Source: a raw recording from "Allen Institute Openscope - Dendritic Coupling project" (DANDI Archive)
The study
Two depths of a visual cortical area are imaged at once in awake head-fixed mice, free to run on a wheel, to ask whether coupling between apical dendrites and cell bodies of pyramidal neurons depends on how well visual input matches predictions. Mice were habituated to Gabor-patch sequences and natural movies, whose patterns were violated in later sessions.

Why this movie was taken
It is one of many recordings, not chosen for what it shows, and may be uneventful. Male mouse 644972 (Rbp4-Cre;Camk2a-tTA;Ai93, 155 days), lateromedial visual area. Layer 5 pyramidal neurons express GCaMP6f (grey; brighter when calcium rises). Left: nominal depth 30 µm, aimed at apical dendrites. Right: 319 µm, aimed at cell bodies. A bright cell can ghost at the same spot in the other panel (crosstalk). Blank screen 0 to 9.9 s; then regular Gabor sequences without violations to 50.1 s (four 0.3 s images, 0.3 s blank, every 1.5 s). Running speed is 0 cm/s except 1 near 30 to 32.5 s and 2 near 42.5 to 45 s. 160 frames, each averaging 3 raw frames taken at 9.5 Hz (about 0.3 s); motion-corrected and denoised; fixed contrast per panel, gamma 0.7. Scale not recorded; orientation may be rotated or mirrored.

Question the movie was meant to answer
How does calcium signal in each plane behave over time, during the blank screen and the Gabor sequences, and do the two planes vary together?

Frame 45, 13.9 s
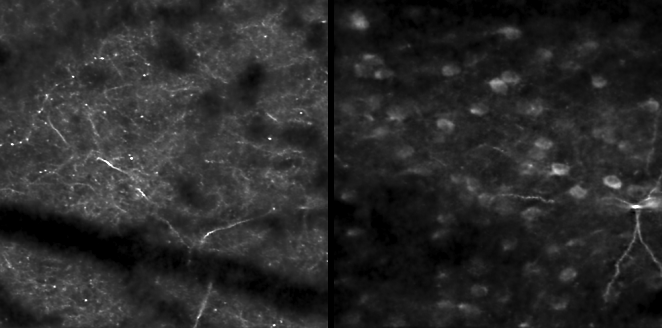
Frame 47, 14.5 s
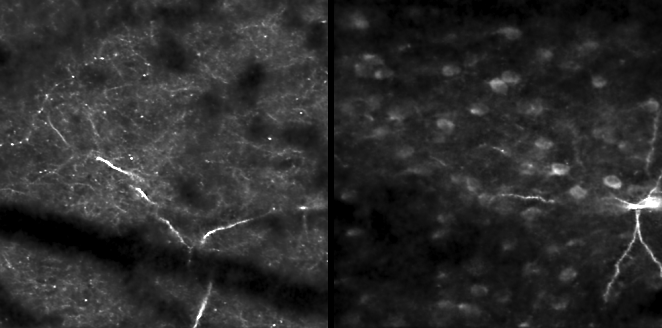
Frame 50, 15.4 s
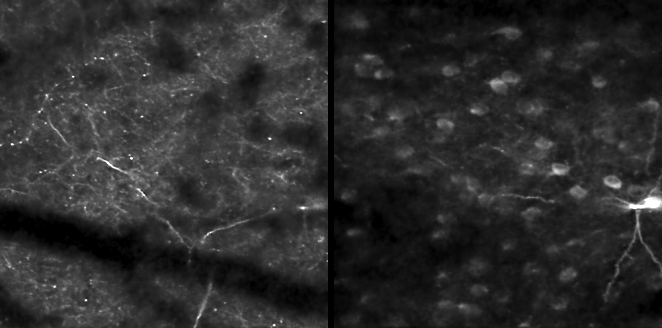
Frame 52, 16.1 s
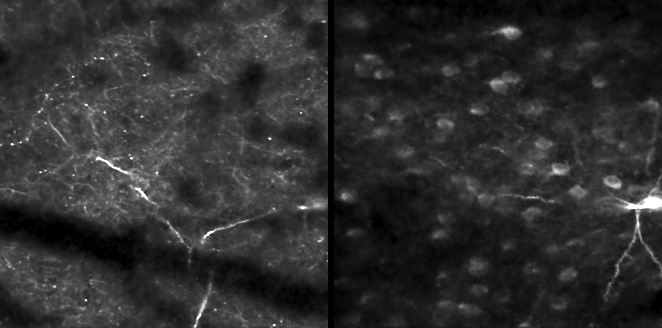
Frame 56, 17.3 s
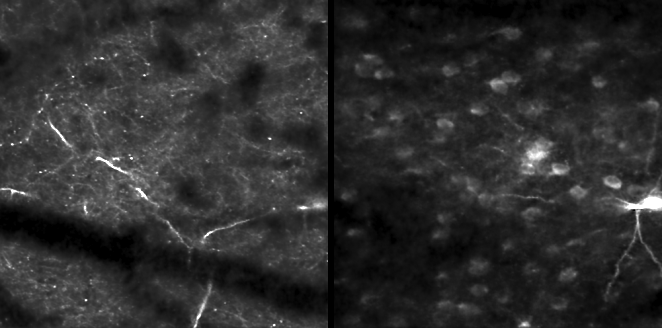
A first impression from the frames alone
One prolonged calcium event lasting over 10 s, rising in two stages and shared by deep and superficial dendrites, with the presumed soma unloading last. Seen: the arbor and superficial branches become slightly clearer near 11 s, surge from 13.6 s and again by 16.1 s, and both sink by 20.8 s. The presumed soma saturates the display until about 22 s and dims only by 27.1 s. Known: GCaMP6f decays in several hundred milliseconds, so one burst cannot explain this. Inference: firing was sustained or a plateau-like state occurred, with faster clearance from thin dendrites. It is by far the longest and brightest event, and it has no obvious lock to the 1.5 s sequence. An unhealthy or overfilled cell, or aberrant activity in this GCaMP line, is an alternative, although the cell returns to a modest glow.

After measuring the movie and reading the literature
Neuron fires in bursts; its body dims slowly
In one recorded event, one deep brain cell brightened in two or three bursts over about five seconds together with branches near the brain surface, and its probable cell body dimmed two to three times more slowly than the thin branches, as is already known for such cells.

This concerns one event in one arbor (1 of 6 movies). Three things it needs could not be tested: that soma, fork and surface branches are one cell, what voltage did, and whether the cell repeats it.

Seen: a forked deep arbor, the bright mass beside it and thick surface branches light up from about 13.7 s, peak at 14.2-14.8 s, fall, peak again at 16.1-17.0 s and show a weak third bump near 18.5 s in some parts. The trough reaches 34-43% of the first peak in fork and surface branches, so these are bursts rather than steps towards a plateau. All six fork and surface regions correlate at 0.91-0.99 at different positions, so same-spot crosstalk is excluded.

The presumed soma unloads last. It clips, but its unclipped rim and its ghost in the other panel both give about 3 s, against 0.8-1.6 s in dendrites. Fitting only from 21.7 s, beyond about 3 s of denoiser reach, gives 2.8-3.2 s. Saturation exaggerates the lag without creating it; averaging over 0.3 s cannot.

Sustained firing is not required. One slower decay turns the dendritic trace into the soma trace (R2 0.97-0.99); across 46 deep sites the same fit has median R2 0.22 and no distant site exceeds 0.8. Against this, if the somatic decay were 1 s, the clip's median, drive would last to 23-25 s, so continued somatic firing remains possible. The soma's decay is the slowest of 35 sites here; heavy calcium load is assumed, not measured.

The first stage near 11 s is unresolved. In 6 of 8 denoised 9.5 Hz panels unrelated sharp events are preceded by a faint rise about 3 s early, but the main deep panel is not clearly one of them. Eight of 11 regions fit that background; three rise more than most in the last second.

Long multi-burst soma events occur in 2 of 5 other movies, one lasting 12 s. Thus the event is uncommon but not unique, and the reader's 'by far the longest' fails. Epileptiform activity is unlikely: one arbor, flat background, none in 11 conditional mice of this line (PMC5604087).

No source paper was found. The nearest paper opened, PMC6974354, already reports tuft-wide coupling and slower somatic kinetics in layer 5; CA3 putative plateaus show similar widths (PMC13475495). What remains is an example in LM, with no new principle.

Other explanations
1. Plateau-like dendritic spikes with complex-spike bursts: about 35%, compatible with the best explanation. For: global, very large, durations like CA3 putative plateaus. Against one continuous 5-10 s plateau: fall to 34-43% within about 1 s. Needed test (voltage or raw-rate data) could not be run.

2. Firing continues in the soma to about 23-25 s without reaching the dendrites: about 15%. For: soma-to-tuft attenuation is documented (PMC6974354), and it follows if the somatic tau is 1 s, the clip's median. Against: the tail is smooth and single-exponential in ghost and rim. Not excluded.

3. Soma and arbor are two cells: about 7%. Against: soma proxies follow every dendritic burst after filtering, and the junction abuts the mass. Needed test (z-stack) could not be run.

4. Unhealthy or overfilled cell: about 10%. For: slowest decay here. Against: modest baseline, returns near it. Nuclear filling cannot be judged.

5. Epileptiform activity: about 2%. Known events are brief and network-wide; conditional Rbp4;Camk2a;Ai93 0/11, against 4/4 with germline recombination (PMC5604087). One arbor here, flat background. This mouse's recombination status is inferred from sparse labelling.

6. Saturation, denoising, averaging or excerpting as cause of the lag: about 3%. Unclipped proxies agree and the tail beyond 3 s keeps its tau. Averaging three frames (0.3 s) is far shorter than the lag.

7. Visual trigger: cannot tell from one event; no comparable event in the clip's other sequences.

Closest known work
NEAREST: PMC6974354 (opened). Same: awake mouse layer 5, soma, trunk and tuft events highly correlated and tuft-wide, rise and decay 'slower in the soma than in the dendrites', decay differences attributed to calcium buffering. Differs: V1, mainly GCaMP6s, semi-simultaneous planes, individual peaks rather than one long event. Left as new: only one example in LM with two planes imaged at once; no new principle.

PMC13475495 (opened). Same: large global putative plateaus, half-width about 5.6 s in soma and 2.4 s in dendrite, caption of Fig. 3C gives mean somatic and dendritic waveforms. Differs: hippocampal CA3, GCaMP8s, averages of isolated events.

PMC5604087 (opened). Epileptiform events in related lines: brief, network-wide, none in conditional Rbp4;Camk2a;Ai93.

Not available: PMC6639136 (Beaulieu-Laroche 2019; known as cited in PMC6974354) and PMC8833814 (DeepInterpolation). That this was the authors' denoiser is inference.

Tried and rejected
- Single burst: R2 0.65-0.83.
- Precursor near 11 s. Isolated sharp events elsewhere are preceded by an elevation beginning about 3 s early in 6 of 8 denoised 9.5 Hz panels (step above 2 s.e.m.); in the main right panel it was only 0.013 +- 0.009 and in other5 left 0.011 +- 0.009. In the 11.2 Hz movie, one panel shows it (0.027 +- 0.005) and one does not. The un-denoised control was too noisy or drifting to be clean. Over 384 such events the median elevation is 3.9% early and 5.7% in the last second. Of our 11 ROIs, 8 sit at or below the 78th percentile in the last second. Three exceed the 90th: E branch 12.9%, upper dendrite 12.9%, and deep process near x520,y195 16.1%, above all 384, though event selection capped values near 15%. So leakage accounts for most ROIs, but a real local ramp from about 12 s in three is not excluded. The small 11.0-11.7 s bump in fork stem and NW branch may be real.
- Bead chain (from 10.4 s, recurring to 44 s) and thin left branches (17.0-17.3 s only): not clearly the same cell.
- Crosstalk as cause of sharing: the left-edge glow is a ghost of the soma, but the fork has none (r 0.02, gain 0.016).
- Clipped soma pixels in the filter model: R2 0.92-0.93, tau 4.8-5.2 s; worse and slower, as clipping predicts.

